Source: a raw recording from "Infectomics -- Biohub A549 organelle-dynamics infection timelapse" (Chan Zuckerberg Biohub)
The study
A collection of live 3D timelapses of A549 human lung adenocarcinoma cells carrying fluorescent reporters, filmed uninfected or with Zika or Dengue virus on a combined label-free and light-sheet microscope. With this marker there are 30 Zika fields (five wells) and 6 uninfected fields (one well); fields of one well can overlap.

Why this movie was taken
It is one Zika field (MOI 5, well B5), not chosen for what it shows. Left: fluorescence, green = G3BP1 (cytosolic; gathers in stress granules), magenta = pAL17, a viral infection reporter. From general knowledge, not the record, such sensors are anchored in the endoplasmic reticulum and move into the nucleus once cut by the viral protease. Right: label-free phase of the same field, one plane. 55 frames, 30 min apart, 3 to 30 h after infection (taking the archive's 'hours post perturbation' as the first frame); 0.227 µm per pixel. Fluorescence is a projection that may not span the whole cell depth, reduced in size, gamma 0.7, fixed contrast; the brightest parts can saturate. Bleaching, drift and focus are uncorrected.

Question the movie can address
Do the distribution and brightness of G3BP1 and the infection reporter, and the cells' appearance, change over this period, and if so when and in which cells?

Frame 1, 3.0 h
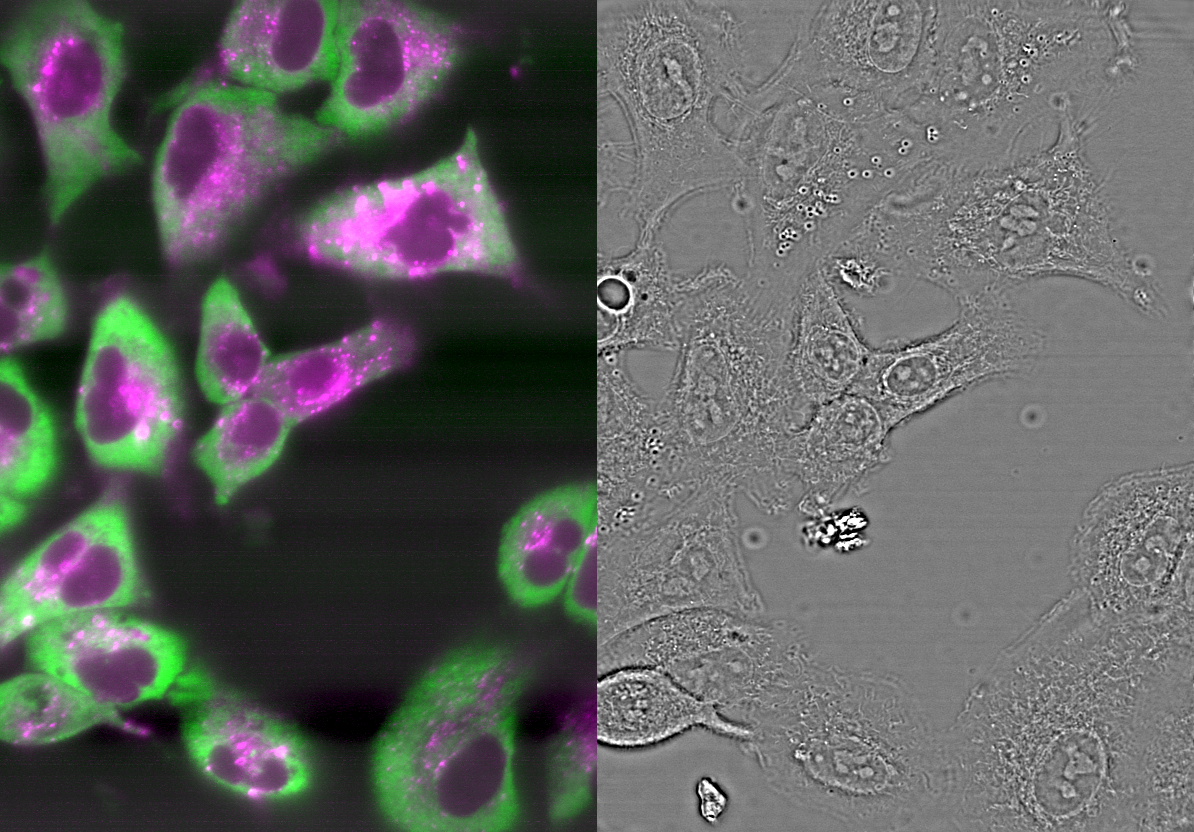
These A549 lung epithelial cells appear to be in an unstressed, pre-replicative or very early infection state. G3BP1 is an RNA-binding protein that normally stays dispersed in the cytosol. When stress stalls translation initiation, it condenses with untranslated mRNA into stress granules. Here it fills the cytoplasm smoothly and is excluded from nuclei, with no clear granules, so any entering virus has not triggered visible condensation.

Zika delivers a positive-strand RNA that is translated at the endoplasmic reticulum, where the viral NS2B-NS3 protease matures. The pAL17 sensor, if it works like related designs, waits on that membrane until the protease frees it to enter the nucleus. Most of its signal now lies beside the nucleus and in cytoplasmic puncta, while nuclei are dimmer, which fits an uncut sensor. The bright blobs in the strongest expressor are probably overexpressed sensor aggregated or held in swollen membrane compartments. Nuclei carry a faint signal, from leak or out-of-focus light, and expression varies widely, so each cell must be its own baseline.

Phase shows mostly well-spread cells with intact nuclei and nucleoli, and some hold round droplets or vacuoles. The film can test whether sensor relocation, G3BP1 condensation and cell damage follow, and in what order.

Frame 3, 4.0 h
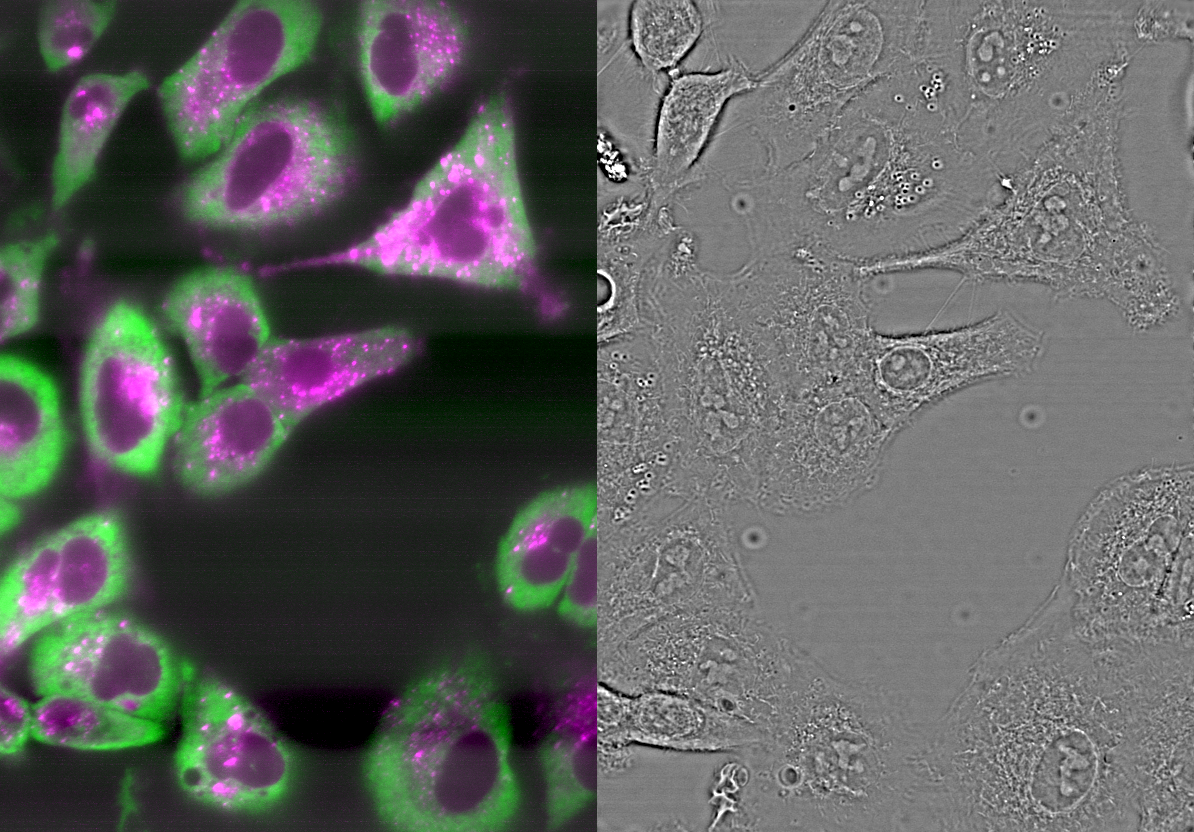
The cells are mainly moving and reshaping, and one of them divides, with no sign yet of a viral or stress response. At the upper left, a spread cell has lost its nuclear outline by 3.5 h and holds two parallel bands of dense material, as expected of chromosome sets separating in anaphase. Sensor puncta scatter around them. By 4.0 h two compact daughters remain joined by a narrow bridge, and G3BP1-poor nuclei are re-forming, so cytokinesis is nearly complete.

The strongest sensor expressor stretches out by 3.5 h, then draws into a triangle with a thin trailing process, probably a retraction fibre left as its rear detaches. Its dense sensor mass beside the nucleus spreads into separate blobs as the cytoplasm is remodelled, which need not mean cleavage because the nucleus stays dimmer than the surrounding blobs. The small cells beside it spread broad, thin margins, while a cell at the lower left rounds up and then re-elongates, so rounding here is reversible and not evidence of death.

G3BP1 remains smooth and cytosolic even in these cells, arguing against stalled translation. One lower cell now holds a round compartment that excludes G3BP1 and shows as a ring in phase, probably a fluid-filled vacuole or macropinosome; one such structure cannot be tied to Zika.

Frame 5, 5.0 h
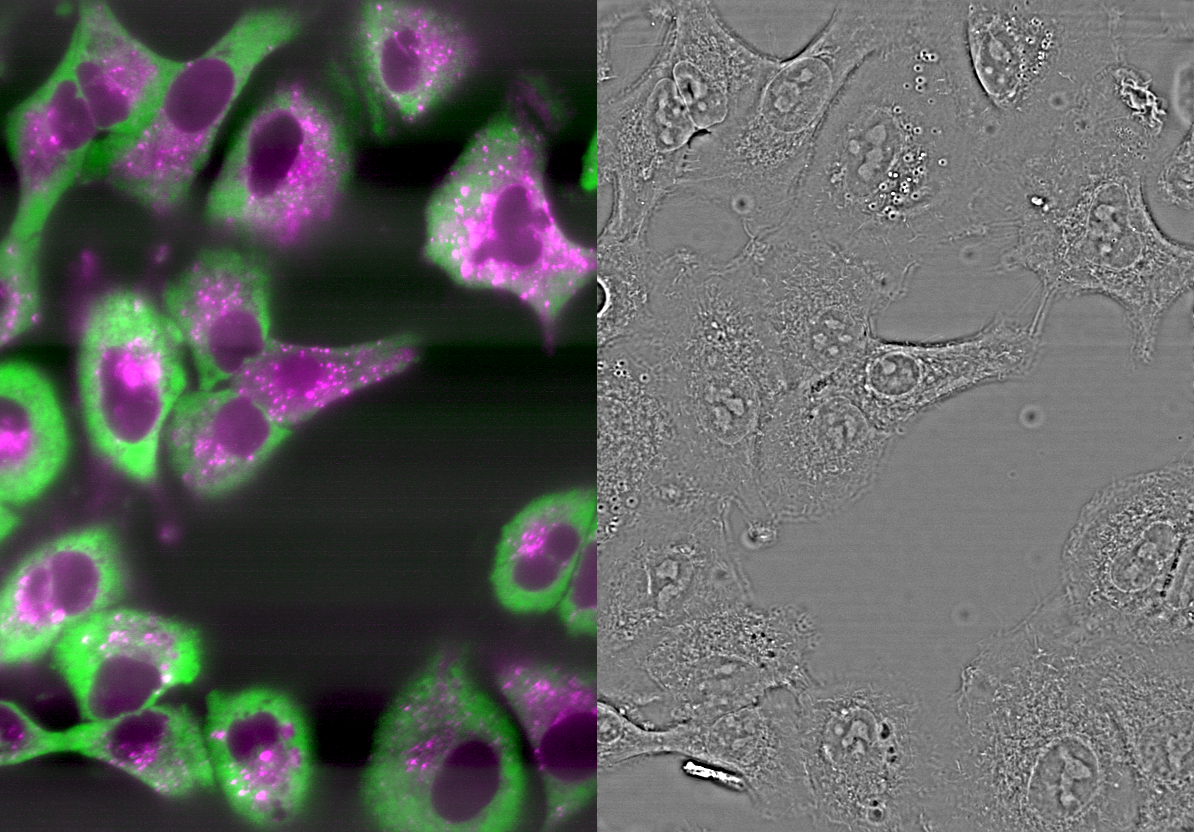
The cells are still migrating and respreading, with no sign yet that viral protease or stress has taken hold. By 4.5 h the strongest sensor expressor has withdrawn its thin trailing process, and it then moves further away from its old rear. This fits the retraction fibre suggested earlier. Its sensor blobs redistribute around an indented nucleus that stays dimmer than they are, so crowding by overexpressed sensor remains likelier than cleavage.

The two upper-left daughters flatten within half an hour and rebuild nuclei with clear nucleoli, so the cell has completed mitosis normally. By 5.0 h their slightly lobed nuclei lie side by side against the shared border. The slender lower-left cell also broadens, again showing that compact shapes are reversible.

In the lower cell, a round G3BP1-free compartment lies on the other side of the nucleus at 4.5 h, either moved or newly formed, and is no longer a conspicuous ring at 5.0 h. Such turnover favours a macropinosome or similar transient compartment over lasting viral vacuolation. G3BP1 stays diffuse, without distinct granules, and local brightening probably follows cell thickness.

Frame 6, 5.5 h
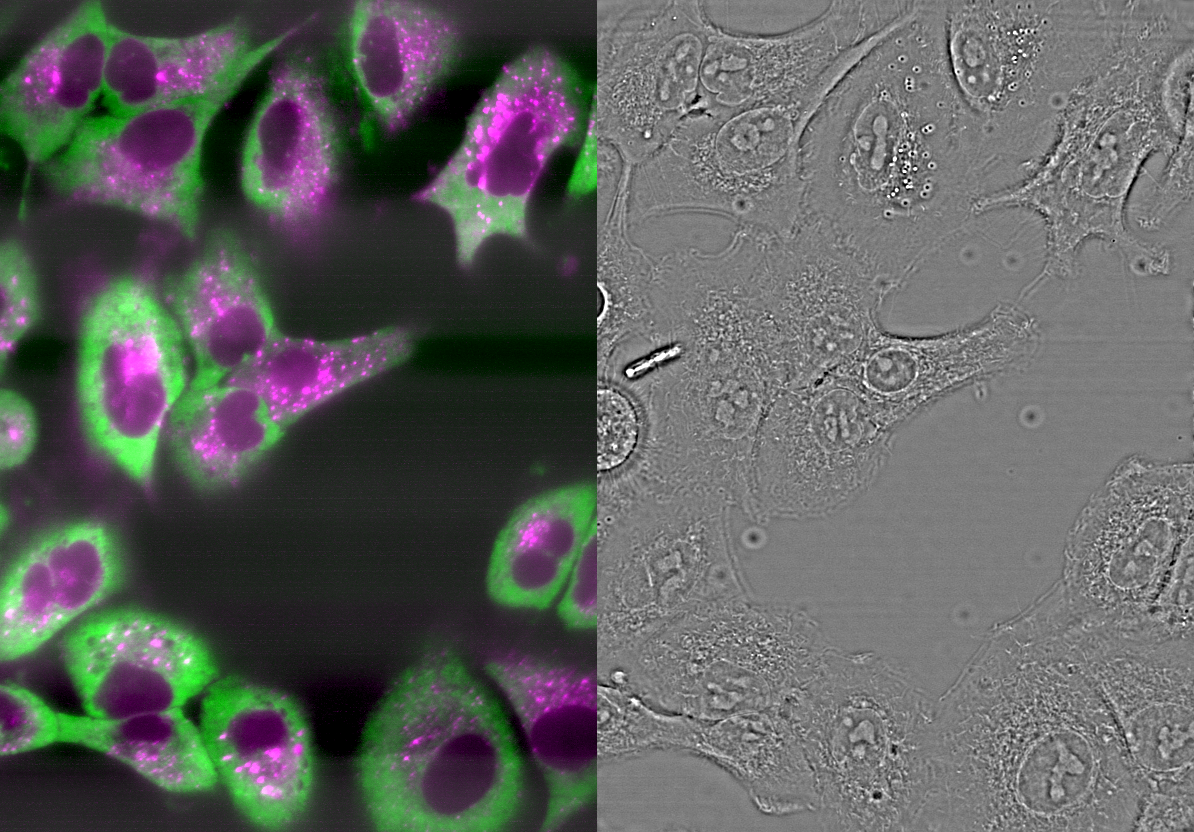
The cells are still mainly migrating and changing adhesion, with no visible stress or protease response. The strongest sensor expressor pulls away from the open area, and its trailing edge becomes concave between pointed corners, as expected when contractile cytoplasm hangs from a few remaining adhesions. Its sensor blobs now crowd the opposite side of the nucleus, leaving the rear rich in smooth G3BP1. This suggests that membrane-bound sensor moves with the organelles while G3BP1 stays freely dispersed. The blobs press against an irregular nucleus that remains dimmer than they are, so cleavage is still unsupported.

At the left edge, a spread cell rounds up within this half hour into a compact sphere with a strong phase rim. Mitotic rounding is plausible, but no chromosomes are resolved, and detachment or early death could look similar.

The upper-left sisters keep adjacent nuclei, with sensor clusters on their outer sides. That mirrored layout is common in new daughters, whose membranes were drawn to opposite poles during division.

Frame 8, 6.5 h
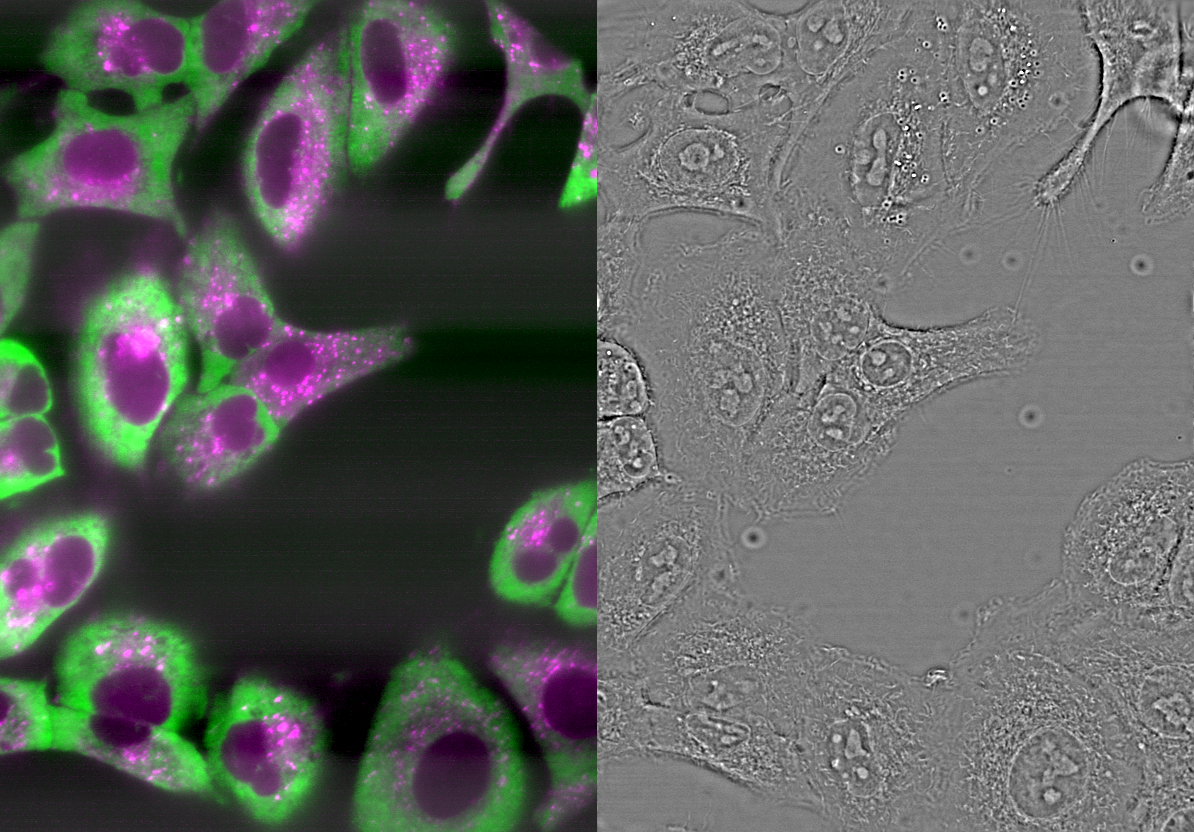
The cell that rounded up at the left edge has divided, so its rounding was mitotic and not early death or detachment. By 6.0 h two round daughters sit side by side, each already with a region that excludes G3BP1, as expected once a nuclear envelope re-forms. Small blebs stud their borders, probably because the cortex is under high contractile tension at the end of cytokinesis. By 6.5 h the blebs are gone and the daughters have flattened against each other, with lobed nuclei typical of recent mitotic exit. This cell can evidently still divide, though whether it is infected is unknown.

The strongest sensor expressor keeps migrating. Its rear narrows into a long tail with a bulbous end, tethered by fine retraction fibres visible in phase, while its nucleus appears to have left the field, ending its use as a cleavage readout for now.

Elsewhere G3BP1 remains without clear stress granules. Most nuclei stay dimmer than the perinuclear sensor; one upper-left nucleus already matches its cytoplasm, which overlying membrane or a little free sensor could explain. Neither stalled translation nor protease activity is evident yet.

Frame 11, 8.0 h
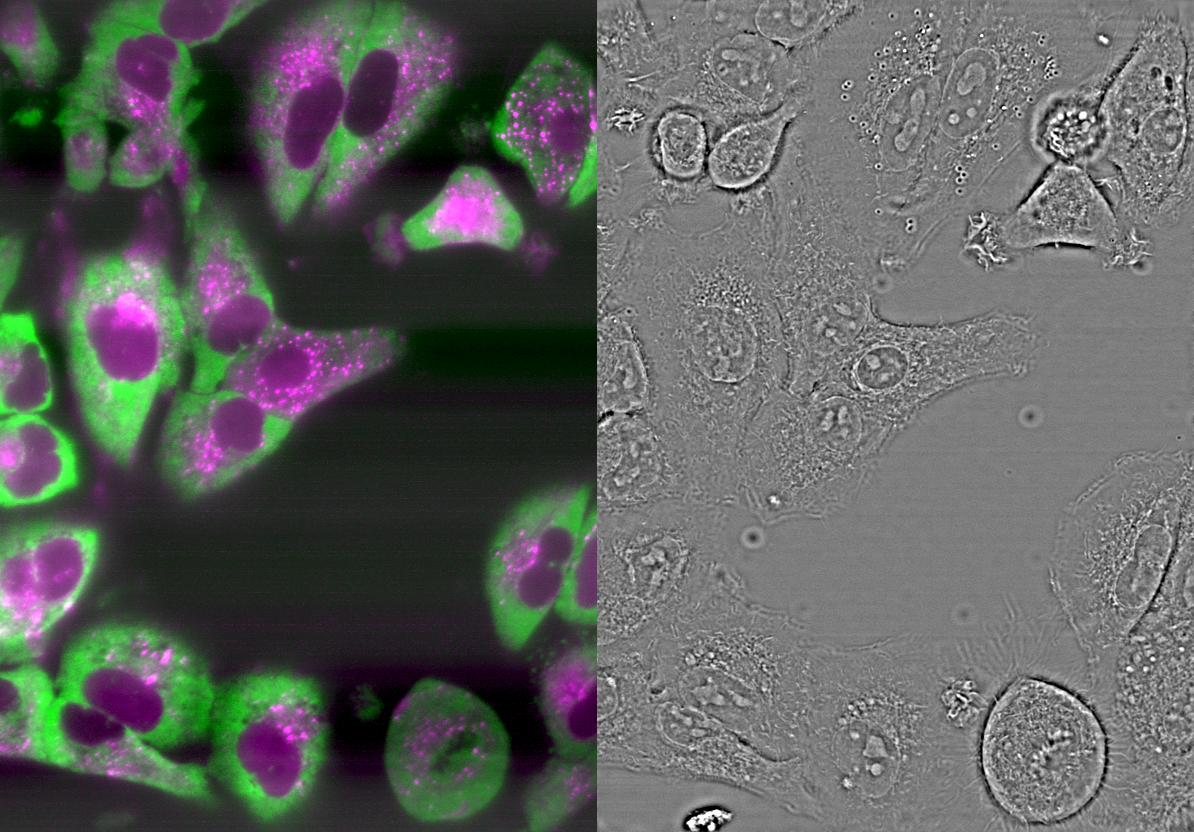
Proliferation continues, with two cells clearly in mitosis and probably a third. The upper-left cell bordering the open gap is still spread at 7.0 h, with sensor gathered over its nucleus. By 7.5 h it has rounded around a bar-shaped zone that excludes both markers, the expected look of a metaphase plate seen edge-on, and by 8.0 h it has become two compact daughters. The large lower cell now shows a similar bar, matched in phase by aligned dense material, while retraction fibres remain attached around it.

Sensor puncta flank both plates, as expected if membranes are kept off the chromosomes. Before dividing, the upper-left nucleus was about a third brighter than its cytoplasm; premitotic rearrangement or overlying membrane could explain this without cleavage.

Where the strongest sensor expressor left the field, phase shows a large rounded cell at the upper edge at 7.5 h, beside the remnant of its tail. At 8.0 h a strongly sensor-positive triangular cell with ruffling corners appears nearby, touching a rounded cell at a narrow point. The rounded partner is almost invisible in fluorescence, probably because it stands above the imaged depth. These are probably two daughters of the strong expressor, though the split was not seen. The triangular cell's nucleus is hidden, so cleavage cannot be judged. G3BP1 remains diffuse, even during division.

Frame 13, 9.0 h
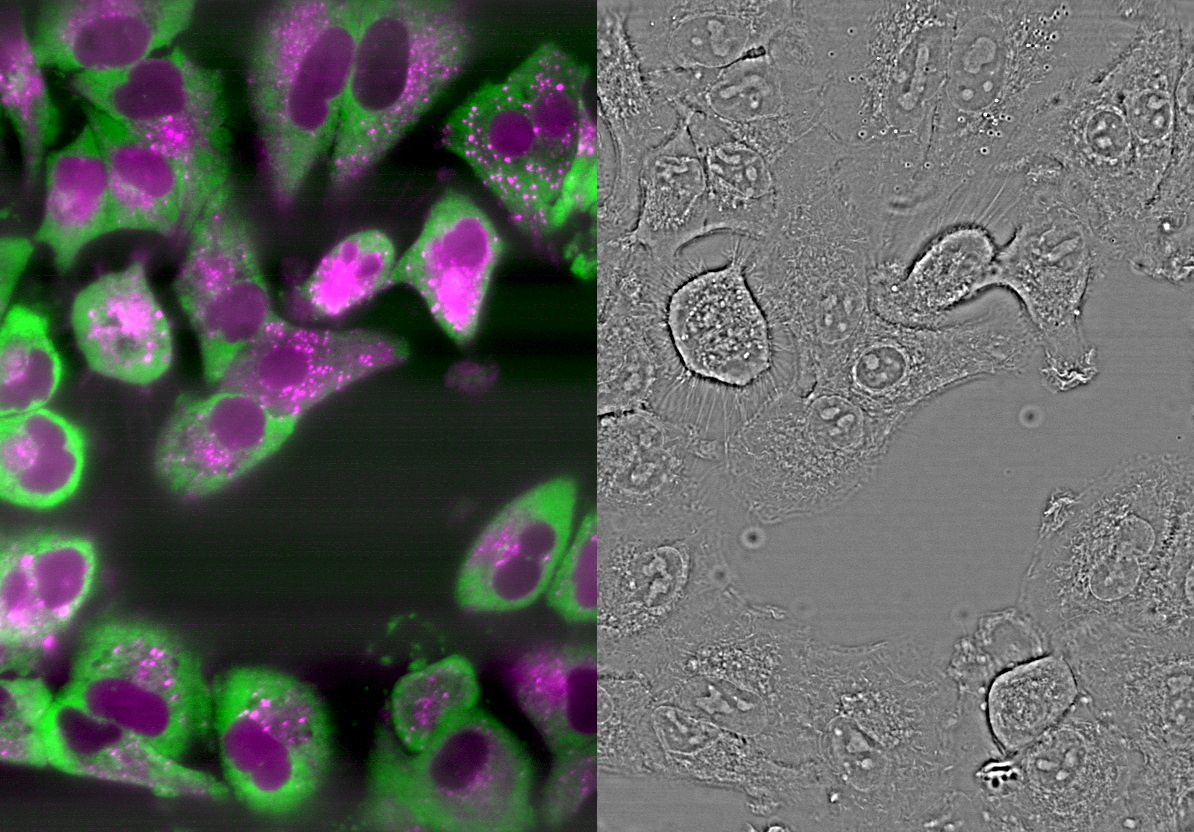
Division continues through this interval, so infection has not visibly blocked the cell cycle. The lower metaphase cell splits into two rounded daughters by 8.5 h. By 9.0 h one has flattened around a re-formed nucleus while the other stays compact, probably because it has yet to re-adhere. The G3BP1-positive beads around them at 8.5 h lie outside the cell bodies, probably on retraction fibres or shed blebs, and are not stress granules. The large left-hand cell, still spread at 8.5 h, has rounded by 9.0 h amid radial retraction fibres. Its nuclear outline is lost and sensor collects centrally, suggesting mitotic entry.

The rounded partner of the triangular cell settles into view at 8.5 h and proves to be an equally strong sensor expressor. At 9.0 h a narrow bridge still joins the two, which fits sisters finishing cytokinesis. In the triangular cell, now spreading, the nucleus is visible and dimmer than the adjacent sensor mass, so cleavage remains unsupported there.

The upper-left daughters have respread with noticeably sensor-bright nuclei, about 1.6 times their cytoplasm, echoing their mother. Sensor trapped during envelope reassembly, overlying membrane or early cleavage could explain this; persistence would favour cleavage. G3BP1 stays diffuse.

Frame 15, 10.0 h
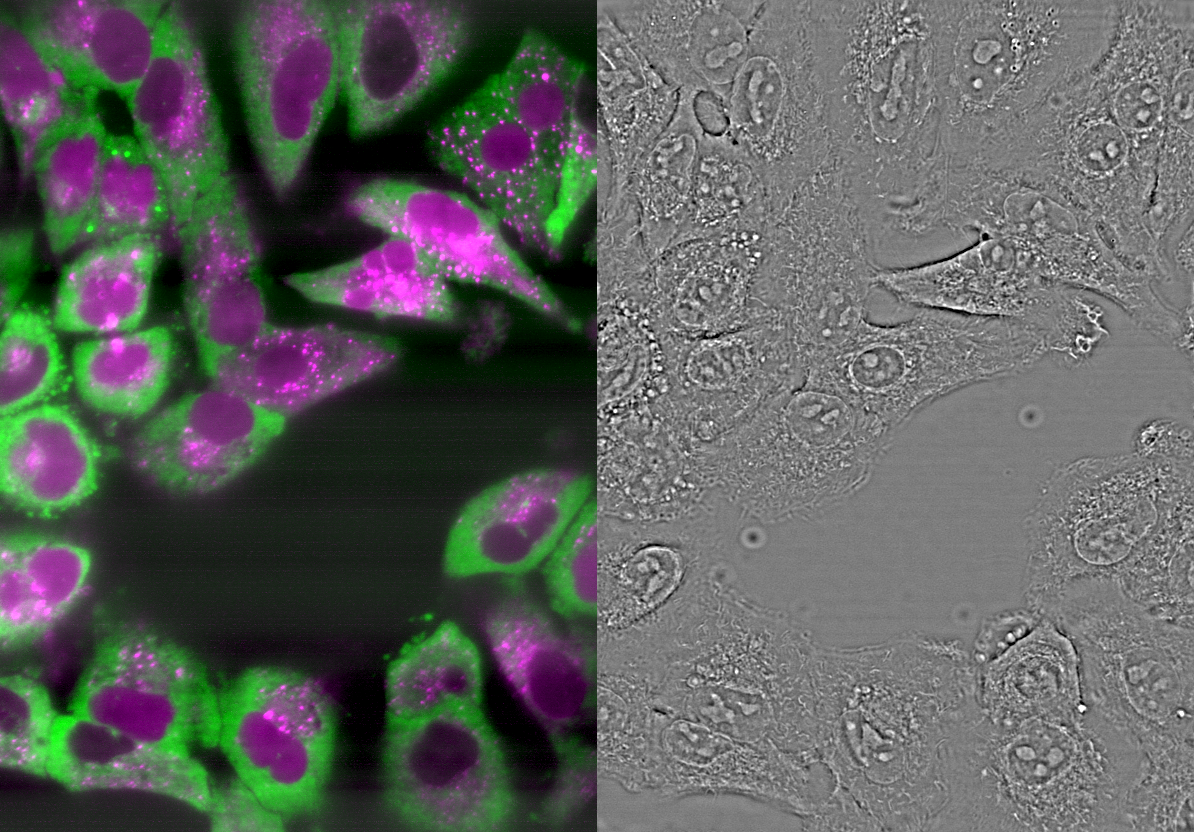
The left-hand cell completes mitosis, and G3BP1 forms its first bright foci outside a dividing cell, though these are not yet convincing stress granules. By 9.5 h two daughters face each other. By 10.0 h they have rounder, smoother nuclei, with sensor clusters meeting at their shared border, perhaps membrane gathered beside the former cleavage site. The compact lower daughter has also respread.

A few discrete G3BP1 spots appear in the sensor-bright upper-left sisters at 10.0 h, as a gap opens beside them. Left-edge cells, probably the 6.0 h daughters, gain similar peripheral beads from 9.5 h, matched in phase by round bodies. The matching bodies favour blebs or retraction remnants, at least at the edge; persistent foci deeper in the cytoplasm would favour stress granules.

The sisters' nuclei hold their sensor level while the cytoplasm around them dims, taking the nuclear excess from about 1.6-fold to nearly 3-fold in an hour. The tall-nucleus cell at the upper edge also shifts, from a nucleus slightly dimmer than its cytoplasm to one about 1.5 times brighter. Loss from the membranes with retention in the nucleus is what cleavage predicts, although cell reshaping contributes. The compact strong expressor spreads to reveal several rounded, sensor-dimmer compartments, suggesting a lobed or fragmented nucleus, perhaps deformed by sensor masses or left by faulty mitosis.

